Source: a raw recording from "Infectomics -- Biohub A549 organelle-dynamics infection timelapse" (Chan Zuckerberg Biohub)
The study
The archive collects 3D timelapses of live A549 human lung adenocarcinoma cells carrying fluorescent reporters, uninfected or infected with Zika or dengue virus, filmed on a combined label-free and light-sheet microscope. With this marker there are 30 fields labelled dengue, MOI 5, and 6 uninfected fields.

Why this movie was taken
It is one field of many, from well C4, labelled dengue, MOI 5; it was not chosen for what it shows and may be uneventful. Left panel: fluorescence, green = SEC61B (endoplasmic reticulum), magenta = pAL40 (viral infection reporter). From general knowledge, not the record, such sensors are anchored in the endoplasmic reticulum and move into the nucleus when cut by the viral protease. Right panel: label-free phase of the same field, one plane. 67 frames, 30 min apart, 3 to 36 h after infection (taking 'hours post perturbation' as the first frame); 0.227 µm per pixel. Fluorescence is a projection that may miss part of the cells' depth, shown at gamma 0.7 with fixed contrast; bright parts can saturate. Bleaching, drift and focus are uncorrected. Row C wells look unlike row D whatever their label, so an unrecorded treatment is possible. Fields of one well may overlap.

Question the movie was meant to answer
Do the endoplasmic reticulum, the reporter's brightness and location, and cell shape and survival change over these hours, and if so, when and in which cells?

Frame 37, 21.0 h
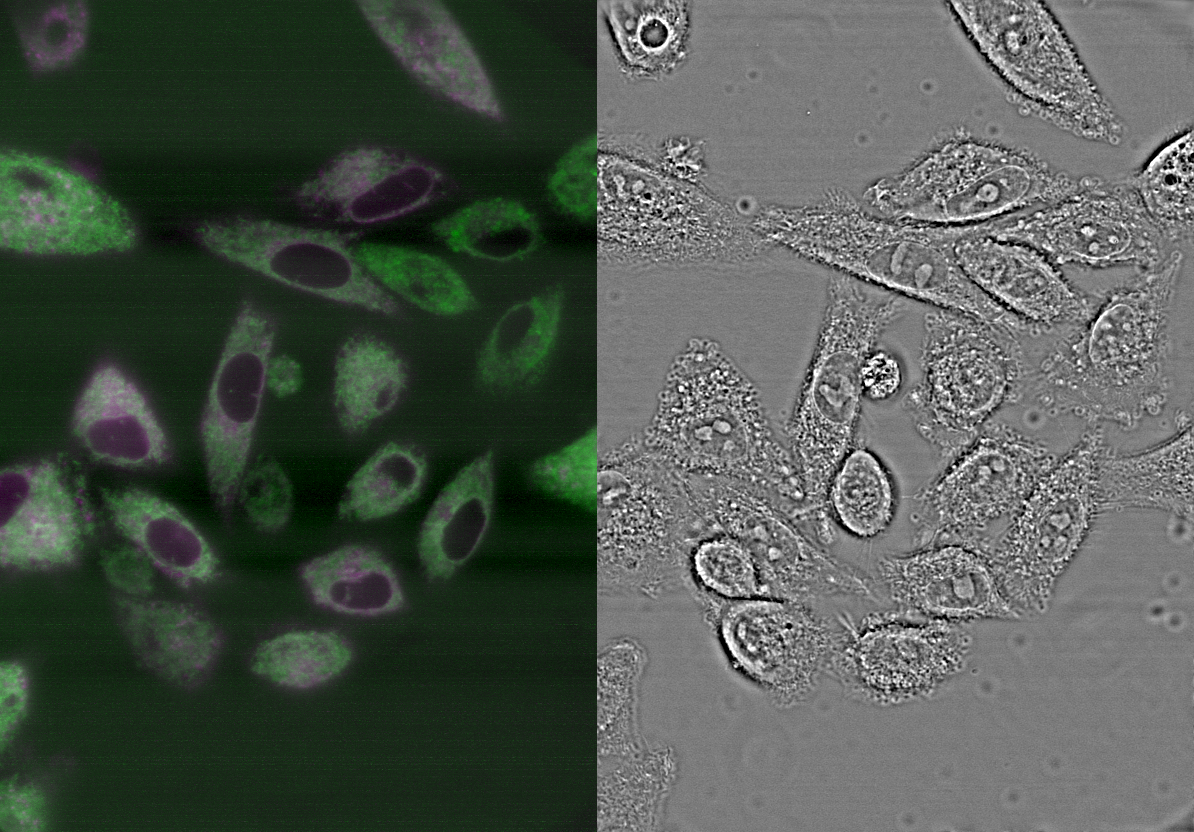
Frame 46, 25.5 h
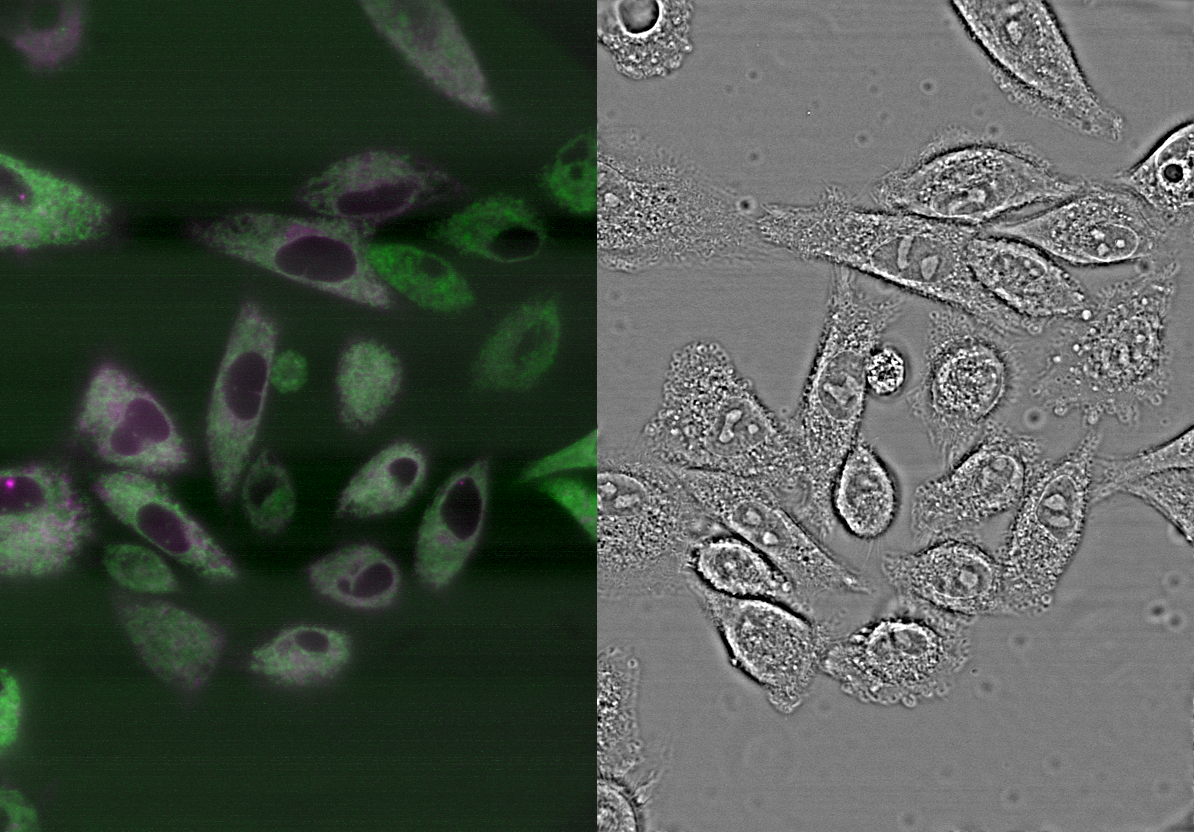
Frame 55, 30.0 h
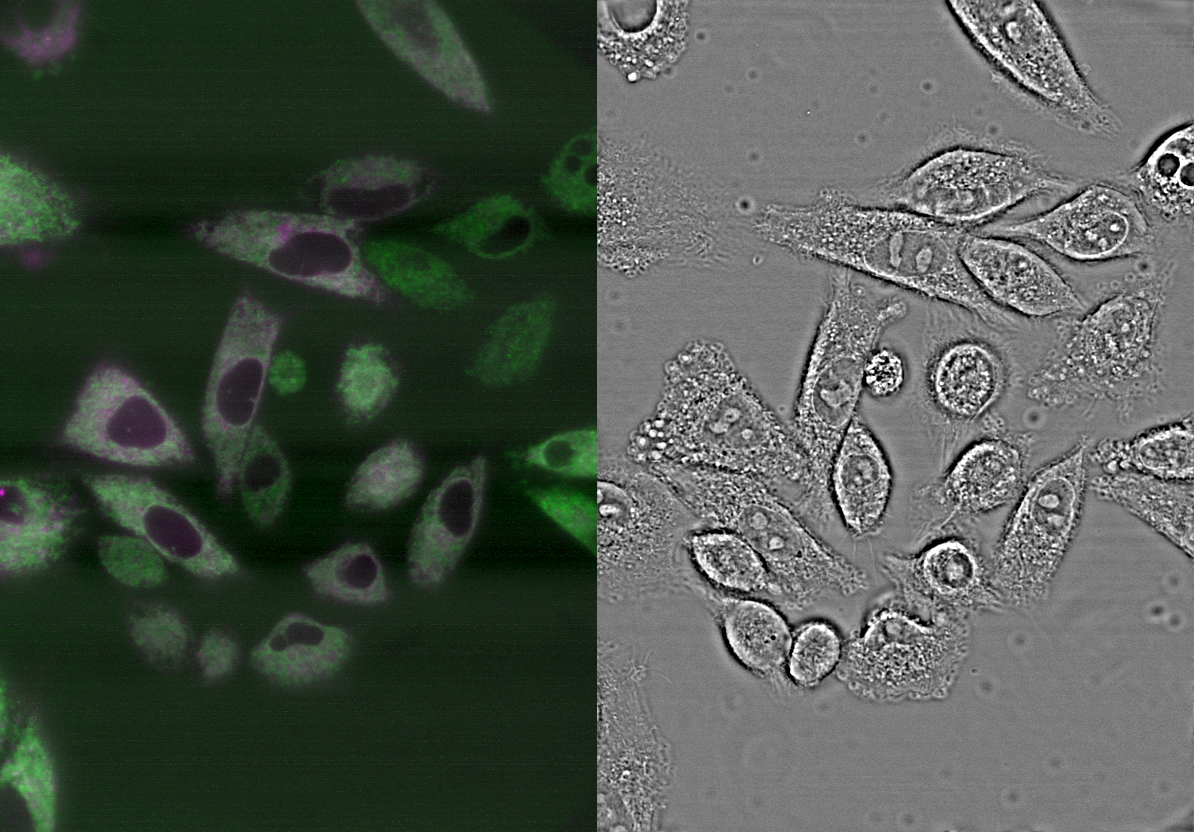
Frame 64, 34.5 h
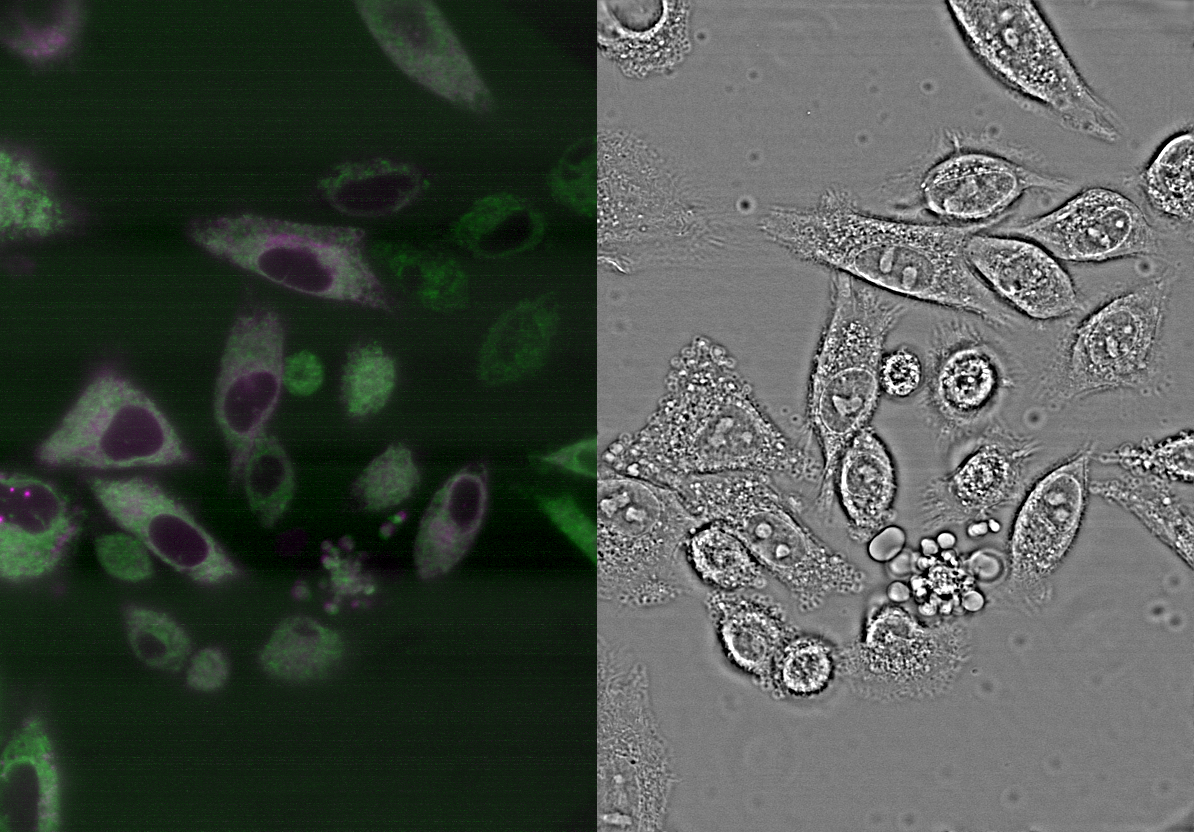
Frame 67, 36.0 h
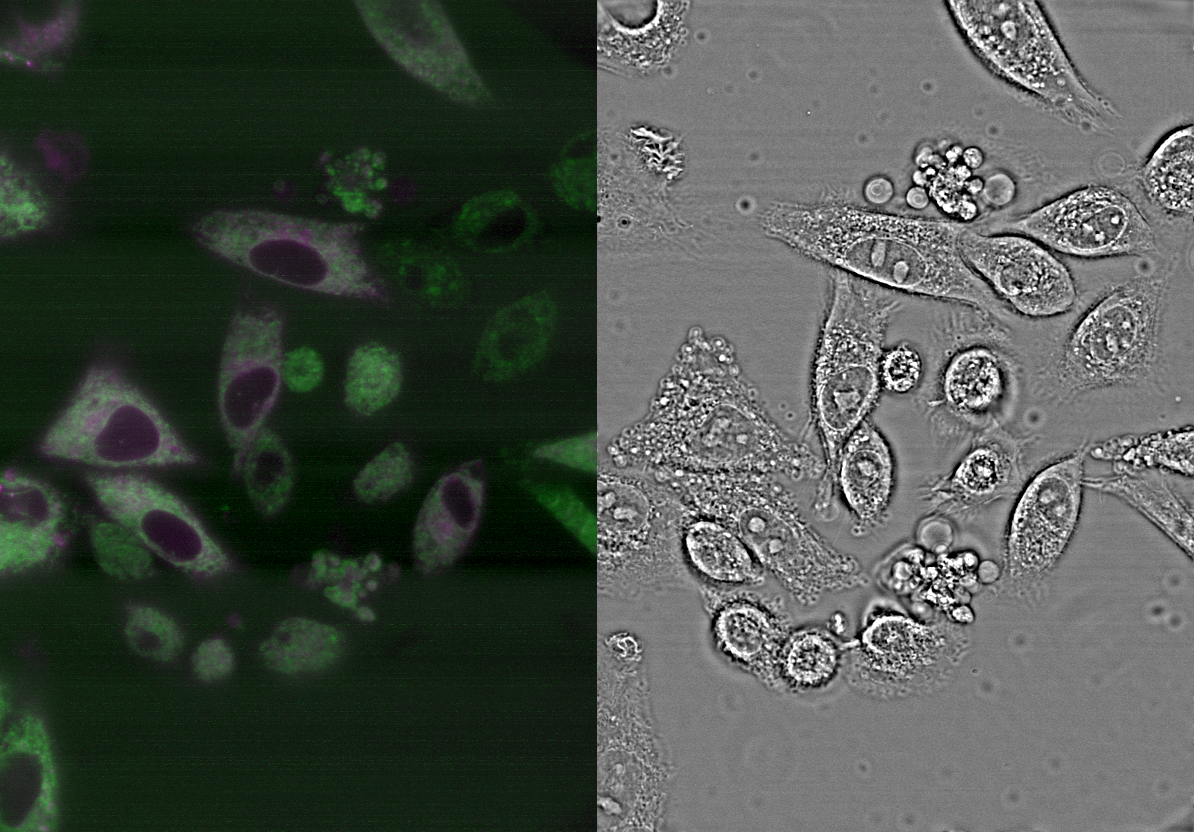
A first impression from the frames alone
ER becomes coarse and patchy in an attached cell, with no fragmentation of the cell. Seen: this cell has an even ER around a small visible nucleus at 13 to 17 h. Its ER looks dense and strandy at 19 to 23 h, dims by 30 h, and from about 32 to 36 h is broken into separate bright clumps on a weak background. Phase still shows a smooth, attached cell with nuclear detail. This qualifies the final note's statement that other survivors keep a connected ER. Inference: ER fragmentation or vesiculation, ER-phagy, stress-induced whorls, virus-remodelled membranes, or a step before death. It is the daughter that inherited most of the large vacuoles, which may or may not matter.

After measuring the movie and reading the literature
Fading cell's ER turns patchy, without infection too
In one narrowing but still attached lung cancer cell the fluorescent endoplasmic reticulum marker fades over about six hours and leaves a few bright patches beside the nucleus; two other fading cells did the same, one of them uninfected, so dengue virus is not needed, but the cause is untested and two of three dying cells that were measured never showed it.

The missing tests come first. Whether the ER is truly broken needs the raw z-stack, and which mechanism acts needs lysosome, autophagy or stress markers; none can be run here. One test went against my first reading: patchy ER is not a general step before death. Of three dying cells measured, only one became patchy; the other two kept an even texture, 0.13-0.18 and 0.08-0.10, up to the last measured frame before blebbing.

What is seen is solid. A daughter cell that inherited most of its mother's vacuoles at about 11.5 h keeps an ordinary ER texture, 0.17-0.22, to 30 h; the reported strandy stage at 19-23 h is not measurable. Then mean SEC61B falls from 85 to 23 and texture rises to 0.51, while the sister reaches 0.21. Dimming earlier frames and adding real background gives about 0.2, so low signal does not explain it. The pattern persists between frames, is not the reporter-rich neighbour, and survives leaving out the nuclear hole. An instrument step at frames 60-61 falls within the rise but does not start it. The patches do not brighten; the rest fades faster. They lie over a granule cluster beside the nucleus in phase. The largest bright object still holds half or more of the bright area, so 'fragmented' is too strong.

Two other cells repeat it. Cell B, just above, goes from 0.13 to 0.42 and then blebs. In uninfected field C2_0006 an attached cell goes from 0.10 to 0.68 as its signal falls from 179 to 13; the last value is rough, but dimming controls fail for both cells. Infection is therefore not required, and the target shows no nuclear reporter, unlike D4 cells. Signal loss goes with patchiness better than death does, since the two non-patchy dying cells had stayed bright, but loss alone is not enough, as the sister shows.

I read this as a real redistribution or selective loss of the ER marker in a few stressed, narrowing cells, at about 60%. Stress is inferred. The main rival is the projection: all three cells narrow or round, and a slab that misses part of their depth could give patches. ER-phagy, lysosomal residue and whorls are possible mechanisms, untested. The nearest paper opened shows GFP-Sec61b condensing into whorls under drug-induced stress (PMC8026990). Three cells with no mechanism add little to it.

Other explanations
1. Projection or optical sectioning: the narrowing cell leaves the projected slab, so fewer membranes are sampled and look patchy; about 25%. For: the slab may not span the cell, all three patchy cells narrow or round, and the nuclear hole changes size. Against: gradual over hours, pattern persists, phase sharpness stable (50.6-55.1; phase is a different channel, so this is weak). The needed test, the raw z-stack, cannot be run.
2. ER-phagy, or marker or autofluorescence in lysosomes: about 20%, overlapping with the best explanation. For: loss of bulk signal, patches on a granule cluster. Against: no brightening; no LC3 or lysosome marker, untestable here.
3. Stress-induced ER whorls: about 8%, overlapping. For: Sec61b condensation is known. Against: no rings, no brightening.
4. Pre-death step: about 10% as a general rule; 1 of 3 measured deaths. Cannot be ruled out for this one cell.
5. Virus-remodelled membranes: about 3%; uninfected repeat and no reporter relocation.
6. Inherited vacuoles as cause: untested, one cell; the vacuoles had gone some 17 h before the change.
7. Low signal, noise or neighbour overlap: excluded.

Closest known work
Nearest opened: PMC8026990 (COPII and ER whorls; passages read). Same: live GFP-Sec61b condensing in stressed cells. Differs: thapsigargin-treated NRK cells, whorls confirmed by EM, condensation within about 2 h; here no known stressor, no rings, no brightening, overall loss. What is left as new is only the slow course in three A549 cells, mechanism unknown.
PMC9098120 (ER-phagy review; passages read): selective ER fragmentation and lysosomal delivery; neither is tested here.
PMC9640912 (FlavER dengue ER reporter; passages read): nuclear relocation and rising perinuclear ER intensity in infected cells; here signal loss and no relocation.
PMC9694026 (abstract only): ER swelling and fragmentation in zearalenone-treated cells; different cells and method.

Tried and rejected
- A general pre-death stage, which I first proposed: narrowed, 1 of 3 measured deaths. Two C3 sister cells died soon after division with no obvious patchy stage in the sampled frames, by eye only.
- First measurement of dying cell A was invalid because the mask missed the cell; redone with tracking.
- The C2_0006 dying cell's values after frame 55 are off the cell and are not used.
- Watershed census of all cells merged cells and included debris; not used for counts.
- Early 'strandy' stage: not supported.
- Nuclear hole, neighbour overlap, noise and the frame 60-61 step as sole causes: rejected.
- Not possible here: z-stack continuity, luminal marker, FRAP, lysosome or LC3 or stress markers, times beyond 36 h.

